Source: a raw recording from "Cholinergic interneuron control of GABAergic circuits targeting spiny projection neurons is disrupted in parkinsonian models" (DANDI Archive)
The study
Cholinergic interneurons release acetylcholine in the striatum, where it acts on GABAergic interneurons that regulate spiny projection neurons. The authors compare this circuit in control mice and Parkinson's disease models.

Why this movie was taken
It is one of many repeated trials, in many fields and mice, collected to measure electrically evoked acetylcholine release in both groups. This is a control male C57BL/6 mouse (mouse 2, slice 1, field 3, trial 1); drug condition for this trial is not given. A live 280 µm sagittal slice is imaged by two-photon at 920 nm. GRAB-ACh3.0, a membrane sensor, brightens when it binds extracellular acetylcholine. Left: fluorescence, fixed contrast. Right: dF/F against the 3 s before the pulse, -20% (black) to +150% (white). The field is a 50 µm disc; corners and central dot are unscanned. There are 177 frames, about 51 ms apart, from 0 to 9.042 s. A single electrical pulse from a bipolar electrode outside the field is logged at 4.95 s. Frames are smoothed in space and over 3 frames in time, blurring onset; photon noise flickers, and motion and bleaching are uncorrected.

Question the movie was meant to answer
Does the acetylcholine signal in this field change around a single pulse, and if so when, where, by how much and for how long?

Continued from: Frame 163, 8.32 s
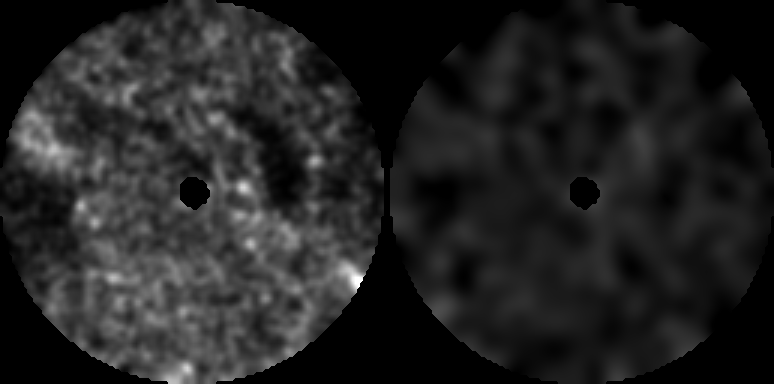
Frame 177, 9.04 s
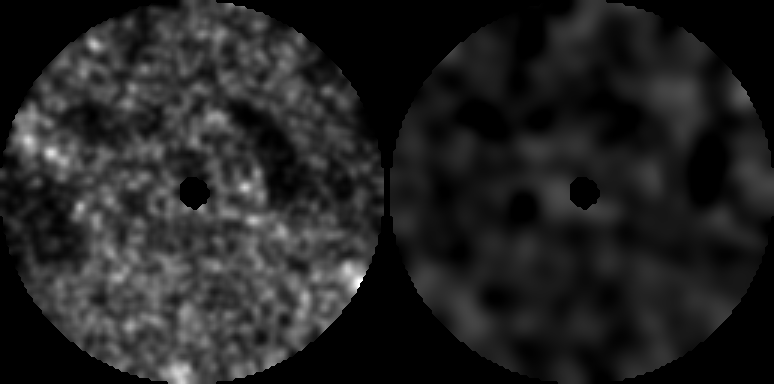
The neuropil ends the recording at its resting acetylcholine level, about 4.1 s after the pulse, with no resolvable further release. GRAB-ACh3.0 reads about 4% below its pre-pulse average at 8.94 s, the end of the slow decline that runs through the whole trial and is probably bleaching. At 9.04 s, bright and dark patches strengthen together without a field-wide shift, probably because the last frame, like the first, has fewer neighbours to average. The dark oval beyond the elongated gap lies where a punctum has faded, so noise or a small tissue shift explains it better than a local acetylcholine loss.

Over the whole trial, one pulse evoked one broad release: sensor brightness peaked within about 100 ms, at about 57% above baseline over the field and 60-75% centrally, halved about 130 ms later, and was back at baseline by about 0.7 s. This fits synchronous release from many cholinergic axons followed by rapid clearance, probably led by acetylcholinesterase. Without blockers or repeats, this trial cannot show how the axons were excited or whether a shallow pause followed.

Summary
Cholinergic interneurons supply the striatum through dense axons. Spikes release acetylcholine onto nearby cells' receptors, and acetylcholinesterase breaks it down. From 0 to 4.83 s these axons produced no release that GRAB-ACh3.0 could resolve above noise, although steady or unsynchronised release could be hidden in the baseline. The sensor sank slowly through the trial, from about 7% above the pre-pulse baseline to about 4% below it; other control fields do likewise, so this is probably bleaching. A faint central rise at 4.88 s, just before the logged pulse, is probably early evoked signal spread backward by smoothing. By 4.93-5.03 s the sensor brightened across most of the neuropil, as expected if many axon sites released together. The centre led the rim by about one frame, but other control fields show the same order, so scan timing is the likelier cause. The signal was falling at 5.09 s, had lost more than half its peak by 5.19 s, and was at baseline by about 5.65 s. Breakdown, diffusion and sensor unbinding probably all shaped this decline. Tissue landmarks stayed within about 0.1 µm, so sideways movement does not explain it. No second field-wide rise appeared through 9.04 s.

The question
Yes: the movie answers clearly that acetylcholine signal rises around this pulse, and partly on exact timing and local pattern. The rise is evident at 4.93 s and peaks at 4.98-5.03 s, at about 57% above baseline over the whole field and 60-75% centrally. It falls to half by about 5.16 s, about 6% remains at 5.45 s, and it is back at baseline about 0.7 s after the pulse. It covers most of the neuropil, weakly in the elongated dark gap, where dim pixels make dF/F unreliable. Smoothing and scan order blur onset and may lower the peak. One control trial cannot give typical size, identify how axons were excited, or compare with Parkinson's models.

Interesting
1. The sensor dims to half in about 130 ms from its peak, with a decay time near 0.2 s, faster than the 0.9-3.7 s reported after stimulation in other slices [PMC9363114]. Acetylcholine clearance and sensor unbinding must both be at least about this fast here. I am confident of the fast dimming, less of which step limits it. Partial acetylcholinesterase block, with sensor off-rate measured separately, would test this; in striatal slices, a drug that inhibits the enzyme prolonged the signal of this sensor [PMC13449880].

2. Neuropil beside the lower end of the elongated gap reaches about 100%, still reads about 66% at 5.19 s against 24% for the field, then falls to about 20% by 5.45 s. A sideways tissue shift is too small to produce this. Denser release, slower local clearance or a small focus change remain; confidence in the difference is moderate, in its cause low. Repeats and labelled cholinergic axons would show whether it recurs beside release sites.

3. No dip beyond the slow bleaching trend and no field-wide rebound follow the response. Any pause in tonic release may be absent, limited to a percent or two, or masked by the sensor; confidence is moderate that no large dip occurred. Repeated trials with simultaneous interneuron recordings would help. Scopolamine could not test autoreceptors with this sensor, because it blocks the M3-based sensor itself [PMC9363114]; spike recordings under muscarinic block would be needed instead.

